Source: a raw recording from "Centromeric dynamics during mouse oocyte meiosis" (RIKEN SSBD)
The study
A collection of confocal time-lapses of mouse oocytes in meiosis, on SUMO, PIAS ligases, Sgo2 and PP2A at centromeres, and on centromeric cohesion.

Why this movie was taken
It is one of several recordings of oocytes expressing mNeonGreen-PIAS1-CENP-C; others in the collection express mNeonGreen-CENP-C, presumably for comparison. Judging by its name, the fusion is meant to bring the SUMO ligase PIAS1 to centromeres through CENP-C; the record does not say so. Left panel: fluorescence, a maximum projection of 10 planes 2.7 µm apart; green is the fusion, magenta is H2B-mCherry (chromosomes). Right panel: transmitted light, middle plane only. There are 59 frames, about 15 min apart, from 0 to 872.7 min; each field is 30 µm wide (0.068 µm per pixel). The stage at the first frame is not recorded, and no drug or stimulus is mentioned. Depth is lost in the projection, and the two panels do not cover the same depth. Images are smoothed, gamma 0.8, with one fixed contrast per channel, so a weak channel may show mostly background; bleaching is uncorrected. Jumps of the whole field are probably the microscope re-centring on the chromosomes.

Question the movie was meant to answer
Not stated; probably, how do the chromosomes and the fusion signal behave over time in an oocyte expressing PIAS1-CENP-C?

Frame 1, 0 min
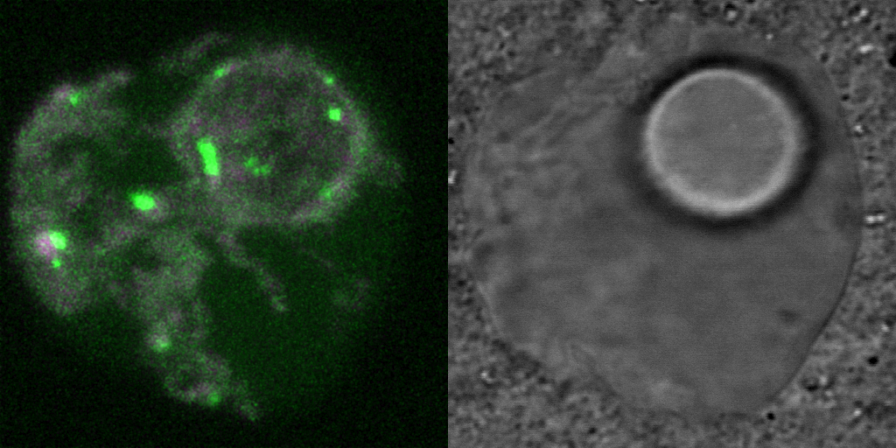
This mouse oocyte is at the germinal vesicle stage of prophase I, with its nucleus intact: a smooth boundary separates clear nucleoplasm from granular cytoplasm, and one large, round nucleolus persists. In mouse oocytes generally, high cAMP keeps CDK1 inactive during prophase arrest, and the envelope breaks down about 1.5 h after release (PMC2082075), so an intact nucleus cannot tell an arrested oocyte from one already released. Envelope breakdown is followed by condensation of 20 bivalents, spindle assembly, and then anaphase I with polar body extrusion. CENP-C normally anchors the kinetochore to centromeric chromatin, so the fusion probably concentrates PIAS1's SUMO ligase activity there, testing whether excess SUMOylation disturbs chromosome attachment, cohesion or segregation.

The chromatin is still decondensed, with H2B spread in faint strands and patches toward one side of the nucleus and in a shell around the nucleolus, and no separate bivalents yet. The fusion is already nuclear and concentrates in about a dozen foci of unequal size on or beside this chromatin, several of them at the nucleolar edge. That is far fewer than the 40 homologous centromeres, so the larger foci are probably clustered centromeres, as is usual for mouse chromocentres, although projection overlap contributes and fusion aggregates cannot be excluded. Weaker fusion signal follows the chromatin and fills the nucleoplasm, suggesting a pool not bound at centromeres. The small foci over the nucleolus may lie above or below it.

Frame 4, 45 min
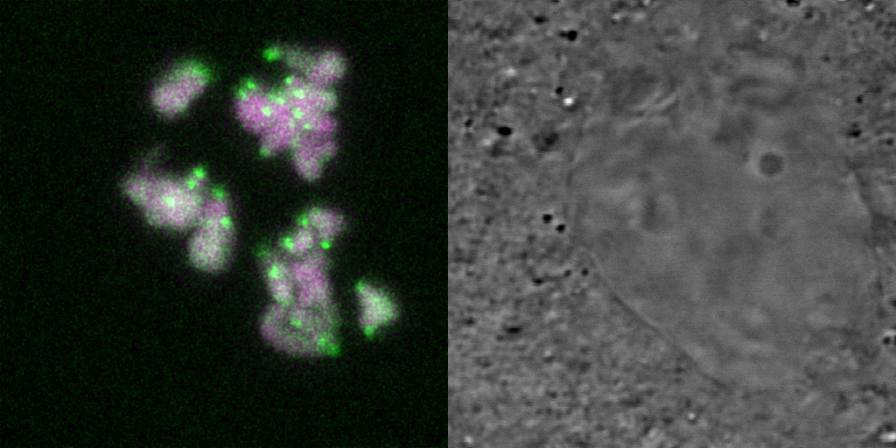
The oocyte has left prophase arrest and entered meiosis I, presumably through CDK1 activation. By 15 min the large nucleolus has disassembled, leaving only small round bodies, and the nucleoplasmic fusion haze is gone. Envelope breakdown has probably released the unbound pool into the much larger cytoplasm. A granule-poor zone persists around the chromosomes, and the smooth edge along part of it at 45 min may be remnant membrane or simply the limit of organelle exclusion.

Condensation runs on more gradually: H2B strands shorten and thicken at 15 min, then become compact bodies by 30 min. At 45 min these lie in several separate groups, too crowded to count 20 bivalents and with no metaphase plate.

The large fusion foci have given way to more numerous, smaller ones, many at chromosome edges. This fits centromere clusters coming apart and makes stable aggregates less likely. Fusion also remains along the chromosome bodies, so its chromatin binding is not restricted to centromeres.

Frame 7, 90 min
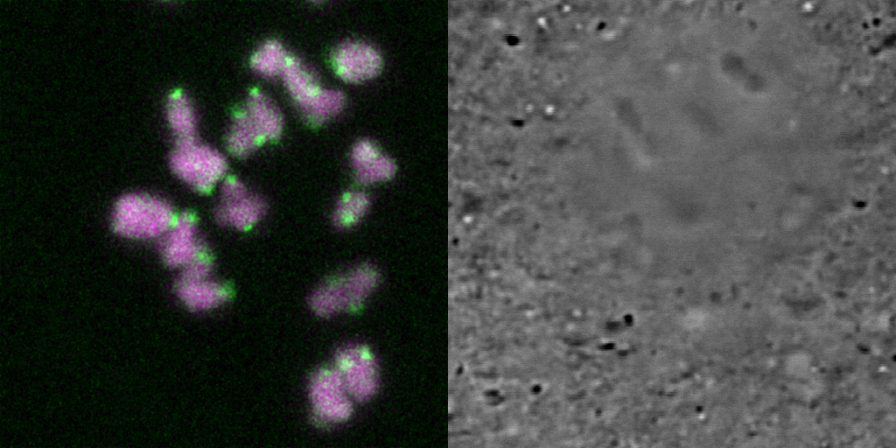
The chromosomes have individualised and the oocyte is in early prometaphase I. The crowded groups begin to open at 60 min, and by 75 min most have resolved into short, smooth bodies, probably single bivalents, though some still touch or overlap and others lie beyond the field, so 20 cannot be counted. Several carry fusion foci at opposite ends, as expected for the centromeres of two homologues joined by chiasmata. These axes point in different directions, so the pairing reflects bivalent structure and is not evidence of biorientation.

The bivalents line a largely chromosome-free centre at 75 and 90 min. In mouse oocytes, growing microtubules push chromosomes outward around the forming spindle, which is probably happening here, though microtubules are unlabelled.

The smooth boundary fades by 75 min and granules encroach on the clear zone, favouring remnant envelope at 45 min. Fusion along chromosome bodies weakens relative to H2B while the foci persist, suggesting loss of non-centromeric binding, although bleaching may contribute.

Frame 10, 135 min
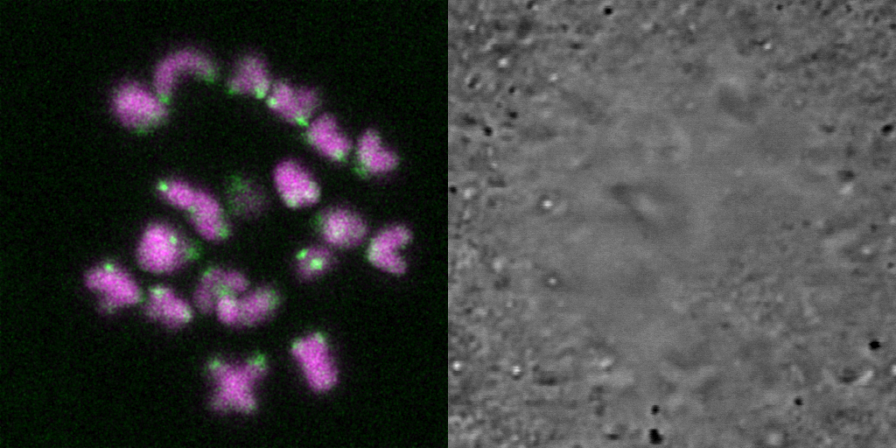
The oocyte stays in prometaphase I. Its bivalents separate further and rearrange around the presumed spindle, but form no metaphase plate. By 135 min most of those in view are distinct, including a cross and an arch. In the cross, fusion foci mark the tips of two arms, as expected for telocentric homologues held by an interstitial chiasma. Both foci face the central space at 120 and 135 min, and the arch also turns its two marked ends inward.

Several other bivalents carry foci on their inner edges while their arms point outward. This resembles the prometaphase belt described in mouse oocytes, where arms are pushed outside the spindle and kinetochores meet its surface. These contacts are probably lateral or unstable, since bivalent axes still vary. The few bodies inside the ring may lie above or below the spindle.

Arm-associated fusion again weakens relative to H2B, and some foci now look dimmer too, so bleaching or chromatin compaction may explain part of the change. No effect of PIAS1 targeting can be assigned yet.

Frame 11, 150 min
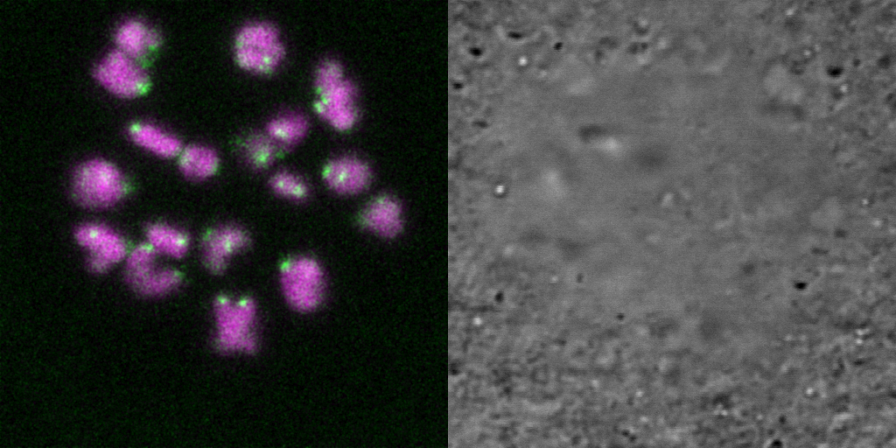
The oocyte remains in prometaphase I, with its bivalents still being repositioned and no sign of congression. The row along one side of the ring at 135 min has broken into widely spaced bodies, while the set as a whole still spans about 22 µm. Pushing and lateral transport by spindle microtubules could do this, but the spindle is unlabelled and 15 min is too long to follow every bivalent.

Centromere-inward orientation persists at parts of the rim: several bivalents keep their fusion foci toward the central space. The outlying bivalent that is probably the earlier cross now holds two foci side by side at its inner end, about 1.4 µm apart instead of about 2.6 µm, with its arms outward. Rotation could shorten the projected distance, but the view gives no sign of homologous centromeres being pulled to opposite poles, so stable biorientation is unlikely here. Fusion stays strongest at the foci, with no clear further loss. This is still compatible with normal early prometaphase.

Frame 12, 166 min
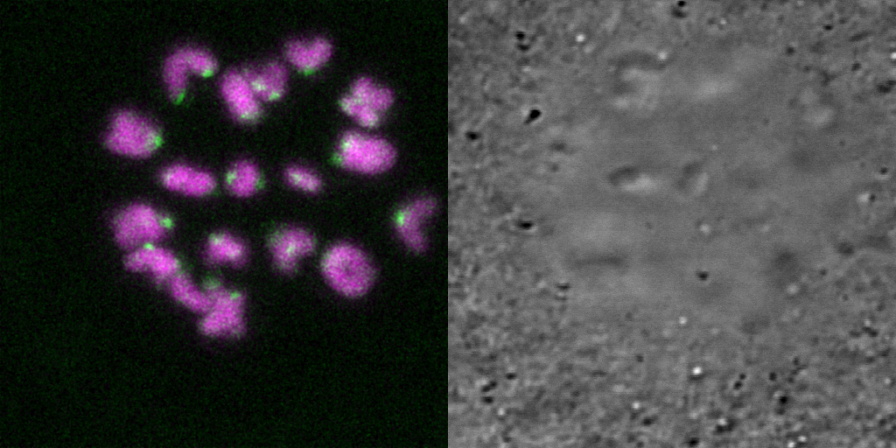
The oocyte remains in prometaphase I, with its bivalents still being repositioned at the spindle surface but not gathering into a plate. The set still spans about 22 µm. Its local pattern has changed: several bivalents now touch or overlap in an arc along one side, while another lies further out on the opposite side.

Centromere-inward orientation is now seen on most sides of the ring. Many rim bivalents hold fusion foci toward the centre with arms outward, and an arch points both marked ends inward, strengthening the comparison with a prometaphase belt. Kinetochores are probably held against the spindle surface while arms are pushed away.

Three inner bivalents, probably the same elongated, round and small ones as at 150 min, now form a loose row. The round one carries foci on opposite sides, but they are about 2 µm apart, much as before, giving no evidence of new tension. Without labelled microtubules, biorientation cannot be judged. The fusion remains on centromeres without clear loss.

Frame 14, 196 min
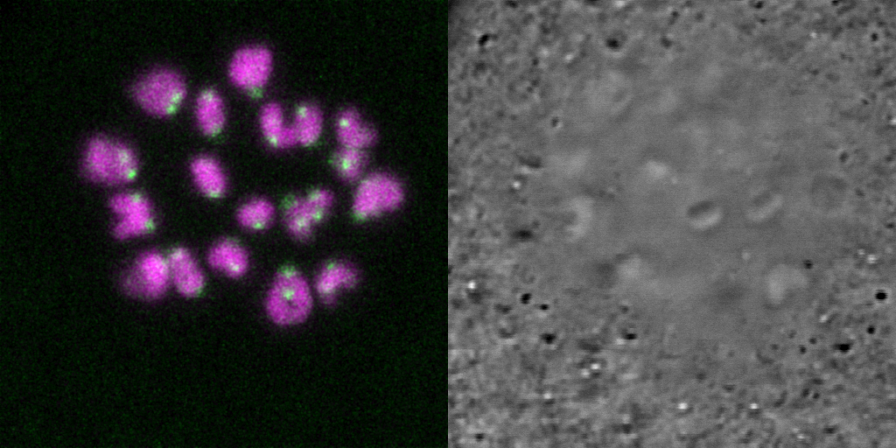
The oocyte remains in prometaphase I, with its bivalents still being redistributed around the presumed spindle. The set still spans about 22 µm, but the touching arc has come apart into single or paired bodies by 196 min, and no bivalent now lies clearly outside the set. The inner bivalents have shifted without gathering into a line.

Belt-like orientation persists: most rim bivalents keep fusion foci inward and arms outward. One carries two foci side by side on its inner face, and a ring-shaped bivalent, probably closed by two chiasmata, has one focus at its inner end and another nearer its centre. Kinetochores therefore probably stay engaged with the spindle surface.

The earlier inference against biorientation was too strong: a ring like this could be a belt viewed along the spindle axis, and projection would then hide stretching toward the poles or a plate seen face-on. The foci persist without clear loss, and no delay can be attributed to the fusion yet.

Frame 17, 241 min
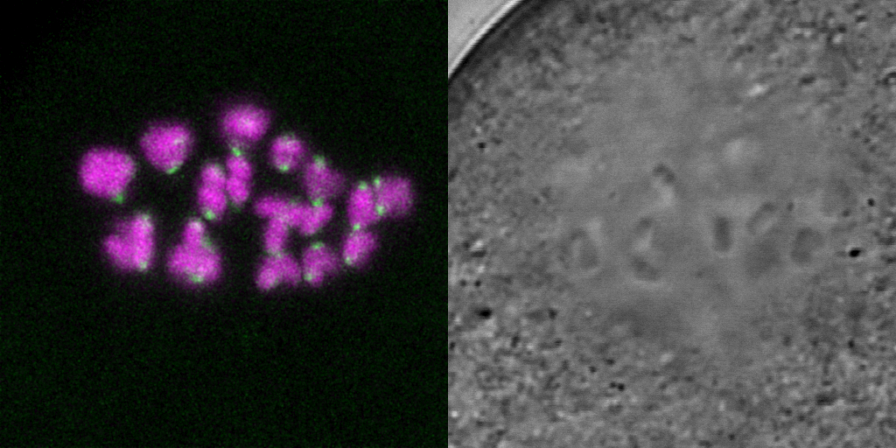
The oocyte remains in prometaphase I, and its chromosome ring has probably tilted relative to the view. Between 211 and 226 min the set flattens along one axis, from about 19 to 13 µm by 241 min, while its length stays near 22 µm. Tilting a ring would do this. At 241 min several bivalents along one long side are sharp in the middle plane, while most on the other side are not, which favours tilt over contraction into a plate. Belt narrowing could also contribute.

At the crowded end, several bivalents now lie across the set's short axis with fusion foci at opposite ends, 2–3 µm apart. Homologous centromeres facing opposite poles would look like this, supporting the end-on belt suspected at 196 min. Others still vary, and stable biorientation cannot be confirmed without microtubules.

The cortex has come into view, about 8 µm from the nearest bivalent. The spindle may be moving outward, but oocyte rotation or a focus shift could also explain it. The fusion persists at centromeres.

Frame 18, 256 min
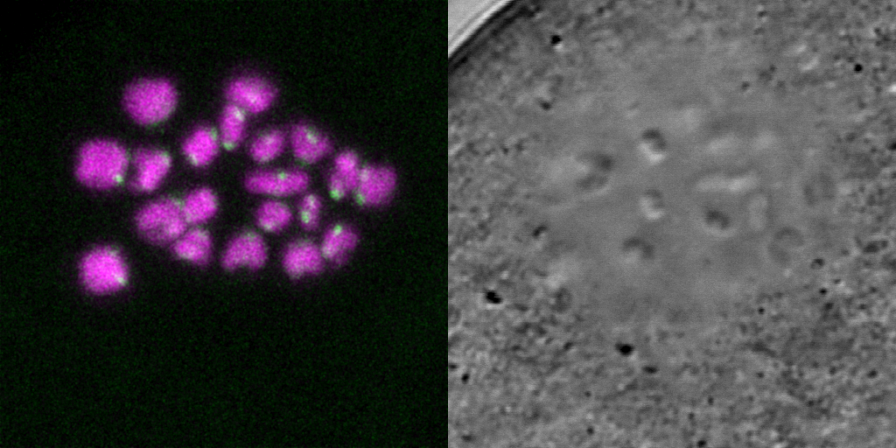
The oocyte remains in prometaphase I, with its bivalents spreading apart again instead of congressing. The crowded end and touching groups of 241 min have loosened into about 20 separate bodies. This matches the 20 bivalents expected, with no sign of early homologue separation, although a few touch and projection could merge or hide some. The set stays about 21 µm long but widens from about 13 to 15 µm.

Bivalents now occupy the former central space, and several across the set's width appear in the middle plane. My earlier tilt explanation is therefore less secure: bivalents may have rearranged individually, perhaps while the presumed spindle also turned.

A few bivalents hold foci at opposite ends, about 2 µm apart, but their axes differ and show no new stretching. The ordered array at the crowded end has not lasted, suggesting attachments are still changing. Some foci look weaker, possibly through bleaching or depth, but centromeric fusion persists. The cortex is little changed, so spindle migration remains unproven.

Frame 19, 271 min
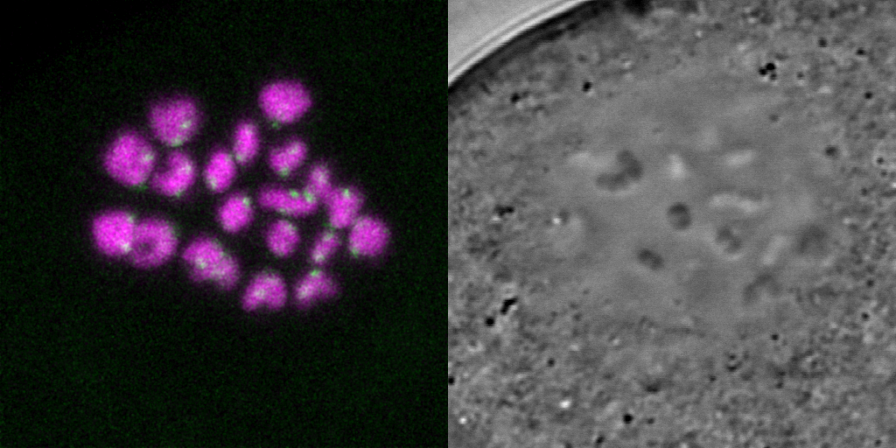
The oocyte remains in prometaphase I, with bivalents still moving individually and no plate forming. The set stays about 20 by 15 µm and still resolves into 19 or 20 bodies, so homologues show no sign of separating. Beneath the local shuffling, one end of the set swings toward one side and the opposite end the other way, by perhaps 10–15°, so the presumed spindle probably turned, although whole-oocyte rotation could contribute.

Three bivalents touching at 256 min have loosened, while a rim bivalent has moved against one that now shows a ring with an open centre. Several outer bivalents again hold fusion foci on inner faces, and one that had almost no visible focus now shows two. This favours depth or rotation over centromeric loss for the earlier weakening.

The nearest bivalent stays about 7 µm from the cortex, giving no evidence of migration. Congression in mouse oocytes usually takes hours, so this is not yet clear delay.

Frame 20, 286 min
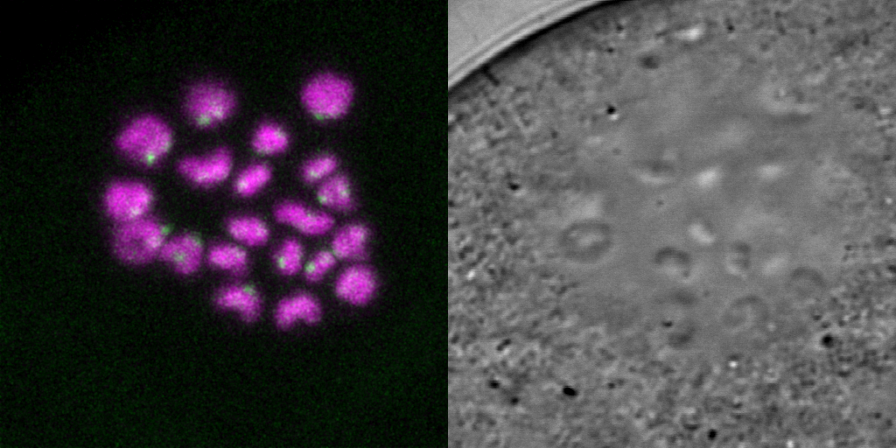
The oocyte remains in prometaphase I, and its chromosome array has probably turned as a unit while bivalents also shift individually. Rim bivalents on every side move the same way around the centre, by roughly 15°. Such coordination favours rotation of the presumed spindle, or of the whole oocyte, over independent transport; the smooth cortex cannot distinguish these.

The set also rounds from about 20 by 15 µm to 18 by 17 µm, so it opens across its short axis instead of narrowing into a plate. Two bivalents that overlapped on one side now appear separate, and about 20 bodies remain, giving no sign of homologue separation. The ring-shaped bivalent now shows its open centre in the middle plane, indicating a change in its depth relative to focus.

Several rim bivalents still hold fusion foci inward, while inner bivalents show mixed axes and often fainter foci. Even seen face-on, this array looks too broad and loose for a mature plate. Congression may be slow, but a matched control would be needed to blame the fusion.

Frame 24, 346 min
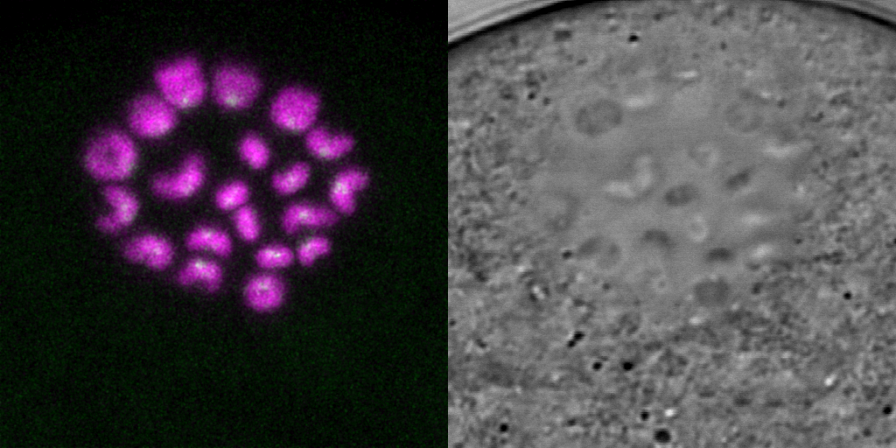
The oocyte is organising its 20 bivalents into a rounded array, possibly a prometaphase belt or early metaphase I plate seen along the spindle axis. Spread at 286 min, the bivalents resolve by 346 min into about 12 around the rim, mostly larger, and 8 mostly smaller ones inside. Several inner ones share the middle plane, which fits a flattened array, although the gaps remain wide and the set still spans about 19 by 17 µm. My earlier view that it was too loose for a plate face-on was too firm.

Rim arms still point outward with fusion foci inward, but foci now lie over the bodies and look fainter. Homologous centromeres stacked along the viewing axis could cause this, as could bleaching or real loss; biorientation cannot be judged.

The array turns again, mainly by 301 min and after 331 min, when the cortex also swings, so whole-oocyte rotation probably contributes. The nearest bivalent is now 3–4 µm from the cortex instead of 6, but the array's centre moves only about 1 µm, so migration remains uncertain.

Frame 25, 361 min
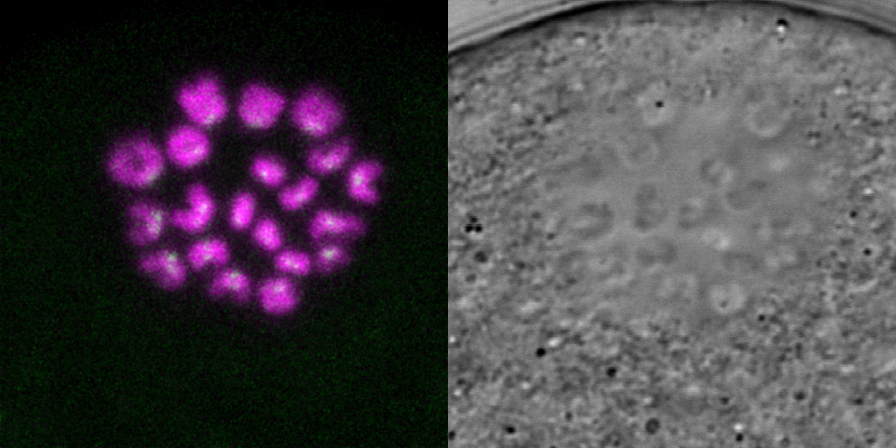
The oocyte keeps its 20 bivalents in the same rounded array, which fits a prometaphase belt or early metaphase plate viewed along the spindle axis. Almost every bivalent keeps its neighbours, and all 20 remain separate bodies, so no homologues have parted. The array still spans about 18–19 by 16–17 µm, too little change to call congression.

Local adjustments continue: one rim bivalent moves about 1.5 µm inward relative to the others, a curved inner one bends more sharply, and the two touching at the centre separate. Attachments are therefore probably still being adjusted within a steadier framework. Fusion foci persist, facing inward on many rim bivalents and lying faintly over several inner ones, as end-on bivalents would show.

The cortex holds nearly still while the array shifts about 1 µm away from it. The nearest bivalent is now 4–5 µm away, so the closeness at 346 min was not the start of sustained migration.

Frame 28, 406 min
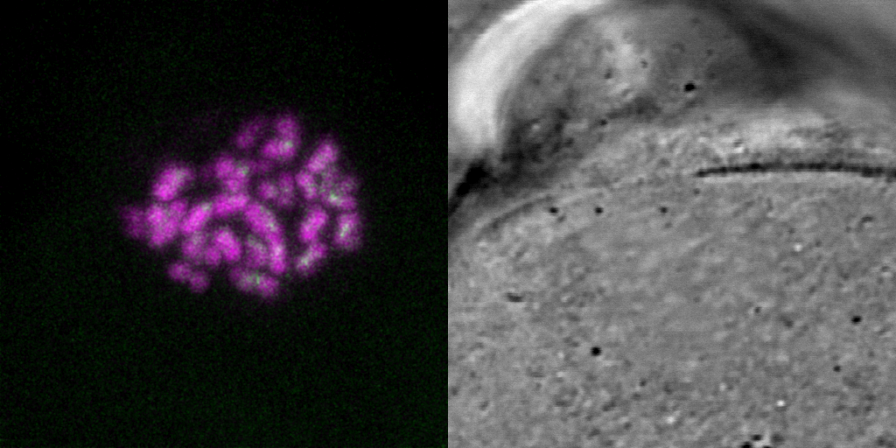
The oocyte has probably entered anaphase I: between 391 and 406 min its 20 bivalents give way to thinner, dimmer, partly overlapping bodies, and a rounded lobe resembling an extruding first polar body rises beyond the cortex. Many of the new bodies look like rods, Vs or paired lobes, as expected for dyads. In mouse oocytes, APC/C activation frees separase to cleave arm cohesin, while Sgo2–PP2A protects centromeric cohesin. Fusion foci persist, but overlap hides whether sisters stay joined.

All 20 bivalents were still intact at 391 min, in an array that had drawn closer together across its short axis (from about 16 to 14.5 µm after 361 min), so the switch took under 15 min. Two separated sets are not distinguishable, perhaps because they moved apart in depth and overlap in projection. That supports the end-on plate reading, and means my cortex distances said little about spindle migration.

Anaphase roughly 6.3–6.8 h after envelope breakdown shows no delay; 7–9 h has been reported for mouse oocytes (PMC6168559). The fusion has not blocked it, but accuracy cannot be judged.

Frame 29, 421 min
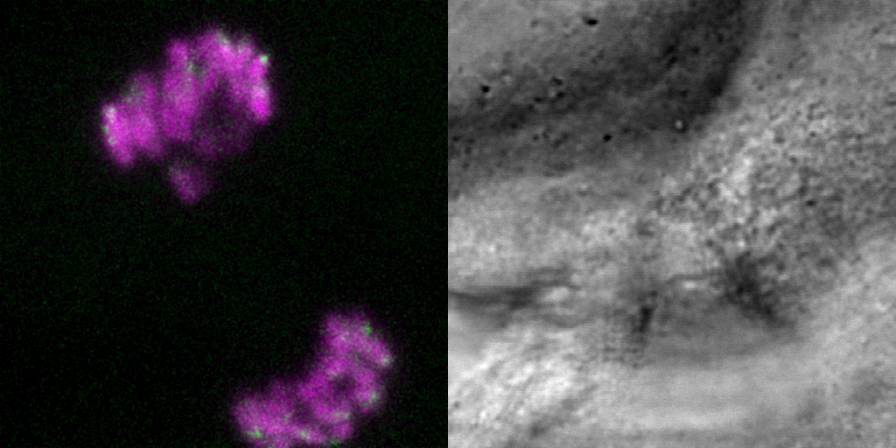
The oocyte is in late anaphase I, with its chromosomes in two compact sets whose centres lie about 21 µm apart in projection; the lower set runs to the field edge. Fusion foci sit mainly along the far side of each set, while chromosome arms trail toward the gap. This is what kinetochores pulled toward opposite poles would show, so PIAS1-CENP-C has not prevented homologue separation.

The separation axis now lies largely in the imaging plane. At 406 min the sets were therefore probably already parting but stacked in depth, and the oocyte or spindle has since turned, so no anaphase speed can be measured. The cytoplasm between them is reorganised, perhaps by furrowing, but I cannot tell which set enters the polar body.

A faint body trails 1–2 µm behind the upper set on its midzone side, possibly a lagging dyad, although depth could create the offset. Crowding prevents counting 20 dyads per set.

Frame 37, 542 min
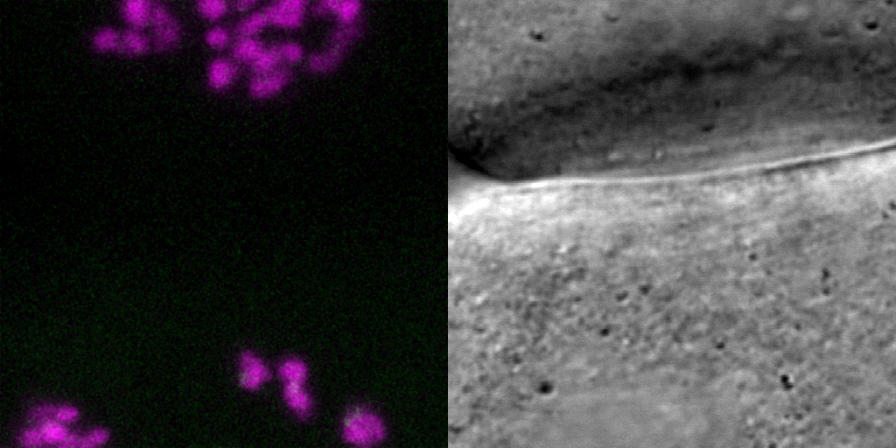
The oocyte has completed cytokinesis and moved into meiosis II without visibly rebuilding a nucleus. The disorganised midzone at 436 min, probably the closing furrow and spindle remnant, gives way by 466 min to a smooth boundary. The upper compartment curves away at both ends of this contact, so it is probably the first polar body, answering my question at 421 min. No chromosome remains in the gap from 436 min, so the trailing body probably rejoined its set, if it lagged at all.

The oocyte's set packs tightly at 436–466 min, and H2B and fusion both brighten on it, as denser packing would do. By 497 min it has scattered into separate condensed bodies across about 21 µm. Prometaphase II could do this as a new spindle forms. By 542 min some bodies are short and isolated; with others outside the field, dyads and prematurely separated chromatids cannot be distinguished. The polar-body set loosens later, after 497 min.

The two products part company in their fusion. At 421 min both sets carried about the same amount; by 466 min the polar body's has roughly a third of the oocyte's, though its H2B is nearly as bright, and by 512 min it is close to background. Both sets receive the same exposure, so the polar body has probably lost fusion from its centromeres around cytokinesis; depth could exaggerate the difference. The oocyte's foci weaken as its set scatters but remain visible at 542 min.

